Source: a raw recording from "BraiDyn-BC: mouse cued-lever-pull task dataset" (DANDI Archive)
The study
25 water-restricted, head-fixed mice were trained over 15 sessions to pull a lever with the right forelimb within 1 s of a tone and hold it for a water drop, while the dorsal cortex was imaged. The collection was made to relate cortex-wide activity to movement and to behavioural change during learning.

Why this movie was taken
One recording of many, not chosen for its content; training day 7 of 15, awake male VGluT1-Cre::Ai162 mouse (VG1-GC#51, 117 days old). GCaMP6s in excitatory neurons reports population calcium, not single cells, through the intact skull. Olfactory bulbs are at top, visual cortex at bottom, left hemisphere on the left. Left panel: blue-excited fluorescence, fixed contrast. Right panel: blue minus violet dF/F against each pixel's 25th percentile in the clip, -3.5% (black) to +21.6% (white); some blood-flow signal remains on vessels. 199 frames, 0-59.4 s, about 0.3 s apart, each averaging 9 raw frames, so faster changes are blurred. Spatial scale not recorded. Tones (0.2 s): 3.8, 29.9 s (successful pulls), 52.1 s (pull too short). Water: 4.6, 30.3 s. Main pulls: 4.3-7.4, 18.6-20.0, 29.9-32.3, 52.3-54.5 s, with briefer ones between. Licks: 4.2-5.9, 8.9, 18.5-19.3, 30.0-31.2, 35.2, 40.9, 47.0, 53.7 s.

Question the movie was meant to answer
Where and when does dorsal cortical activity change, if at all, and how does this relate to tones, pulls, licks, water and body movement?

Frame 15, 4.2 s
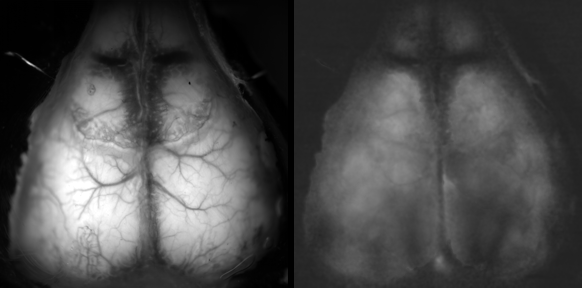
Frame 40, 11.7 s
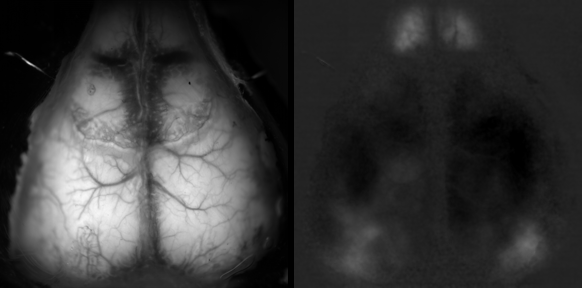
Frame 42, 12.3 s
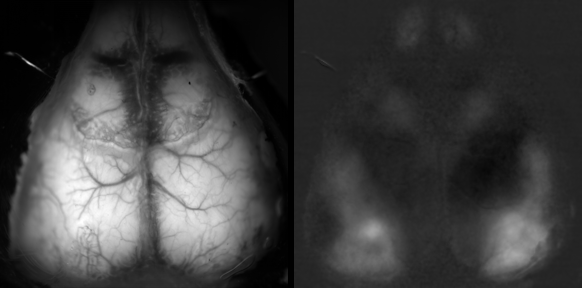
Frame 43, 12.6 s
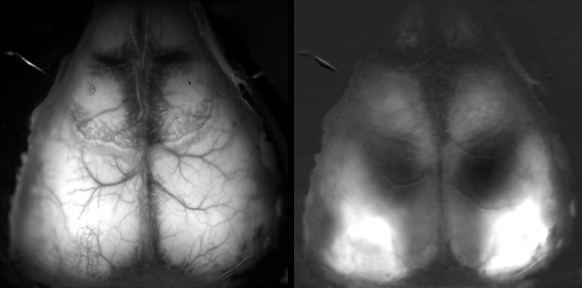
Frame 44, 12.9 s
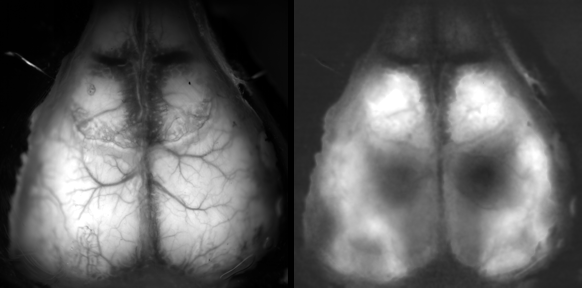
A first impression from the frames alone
Tones and pulls may ride on a self-paced action cycle of about 5 s. The logged main and brief pulls start near 4.3, 9.1, 13.2, 18.6, 24.5, 29.9, 35.0, 40.6, 46.8 and 52.3 s, which is 4.1-6.2 s apart (about 5.3 s on average) whether or not a tone sounded. Only the very brief pulls at 43.0 and 55.7 s are left out. Several release-to-next-pull gaps are tightly grouped: 13.7 to 18.6, 20.0 to 24.5, 25.1 to 29.9, 35.8 to 40.6 and 47.3 to 52.3 s, each about 4.5-5.0 s. Frontal populations re-emerge about 3-4 s after release in these gaps (17.4, 23.7, 28.2, 39.0-39.6, 50.1 s). The notes treat each build-up separately. Together they suggest a timed or rhythmic drive, possibly learned waiting or an infraslow arousal cycle, with cued pulls as members of the same series. Rhythm, interval timing and chance cannot be separated with so few cycles.

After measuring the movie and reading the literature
Mouse pulls and cortex repeat every five seconds
In one minute of one trained mouse, ten bouts of lever pulling, each with a burst of activity across the cortex, came about 5 seconds apart whether or not a tone sounded; the task's own pull-free wait before each tone probably shapes this spacing, but that cause was not tested.

What could not be tested comes first. This is one minute of one mouse; no full session, other task day or altered tone rule was available, so learning and cause are untested. The reader's check, that frontal build-up predicts the next uncued pull, was not significant (n=7-9). None of five other movies shows a significant cycle, though an added rhythm was often missed there.

What is seen is a series of actions. Ten of ten pull bouts coincide with a cortical burst; shifted times match at most six. Bursts found without the log are 4.2-6.3 s apart, and the cortex-wide signal peaks at 5.7 s. But three of 13 pulls have no separate burst. With them the intervals are much less regular (CV 0.37), and the 'tightly grouped' gaps are the five longest of twelve.

The task explains part of this. A tone waits 3-4 s and pulls extend the wait; nine of nine eligible tones came 3.5-4.9 s after release. Cued pulls therefore join the series partly by construction. Simulated memoryless pulls under that rule are less regular (corrected p=0.014-0.017), yet unmerged tests give p=0.026-0.34, and a matched burst-train test gives p=0.05. The excess is modest.

Self-timing is the best remaining reading. Three of ten uncued gaps reached 4.5-4.9 s; one of three answered tones here, and three of nine over three mice, was followed by a pull within 0.1 s. Frontal signal was up 2.6 s before two of two testable tones, but 16% of quiet moments do as well. In the five long gaps it climbed towards both cued and uncued pulls, most steeply before the cued 52.3 s pull. An intrinsic arousal cycle is not excluded.

Could processing have made it? Averaging nine raw frames blurs timing to 0.3 s and cannot resolve 0.0-0.2 s delays; those come from the log, rounded to 0.1 s. A fixed per-pixel baseline adds no rhythm. There are no duplicated frames, image shift is at most 0.05 px, and the unsubtracted blue fluorescence agrees (r=0.95); residual blood flow is reduced, not excluded. Excerpting is the real risk: task clips start about 3.8 s before a tone, and a regular minute may be chance within a 30-minute session.

The nearest paper opened, PMC9671502, already reports mice learning a 3 s lockout, pulls at fixed slow cortical phase, and oscillations likely enforced by repeated pulls. Left as new is only the tone-cued setting, in one mouse-minute.

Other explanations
(a) Task rule plus movement bursts and chance, no timing by the mouse: about 22%. FOR: unmerged statistics marginal; snippet-train spectral p=0.05; 0 of 5 other movies. AGAINST: log-free ten crossings, CV 0.10-0.12; corrected p=0.014-0.017.
(b) Intrinsic infraslow arousal cycle that triggers pulls: about 10%. FOR: one strong 5.7 s peak; olfactory bulb lower just before pulls (p=0.006). AGAINST: no significant cycle at rest in 2 of 2 same-mouse movies, at low sensitivity; pull-locked model (R2 0.52) cuts peak power fraction from 0.62 to 0.30, which either direction of cause could give. Cause and effect cannot be separated here.
(c) Clock counted from pull onset rather than wait counted from release: about 6%. FOR: nine selected intervals, onset CV 0.12 vs release-to-onset 0.29. AGAINST: long rewarded holds include drinking; over all 12 gaps hold duration does not predict next gap (rho -0.17, p=0.61); lag-1 r +0.34, n=9, so no correction of early or late pulls.
(d) Artefact of processing: about 2% (see full report).

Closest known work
Nearest: PMC9671502 (opened in part). Mice self-initiate lever pulls under a 3 s no-pull lockout with widefield calcium imaging. SAME: four of six mice learned the lockout, inter-pull intervals peaking at 3 s (Fig. 1 supp. 2); pulls fall in narrow phases of slow cortical oscillation; oscillations 'likely enforced by repetitive and stereotyped recent lever pulls'; change seconds before movement. DIFFERS: no tone. LEFT AS NEW: only that in a tone-cued task one mouse-minute shows cued and uncued bouts in one about 5.3 s series, with tones scheduled after pull-free time.
PMC12307678 (source, opened): same data, pull-aligned activity and pull rates; no interval analysis found in the text read.
PMC8860451 (abstract opening only): self-timed licking after a cue, dopamine ramps over seconds; different movement and signal.
PMC11080647 (abstract opening only): self-timed lever presses, mesocortical axons; no cortex-wide imaging mentioned.
PMC10592480 (abstract opening only): cortex-wide dynamics predict spontaneous state; no lever timing stated.

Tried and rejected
Additive extension rule (each pull adds 3-4 s): rejected, as it predicts no tone before 28.3 s in rec_16130979, where one came at 27.0 s (logs; inference). Fixed-band spectral p=0.000 used a band picked from this clip; replaced by the band-free test. First drop-three test wrongly protected the last onset; redone in a check. Single 3.45 s merge window was chosen after seeing the data; replaced by nine windows with correction. Strict reset rule (tone at 3.9-4.9 s after release) predicts 0.13 uncued gaps of at least 4.4 s vs 3 seen; the looser rule predicts 1.17, P=0.09 for 3 or more, so those gaps alone do not prove timing. Frontal onset, trough or olfactory-bulb minimum as predictors of pull time: none significant. Searches for cue anticipation and infraslow arousal gave no closer match.

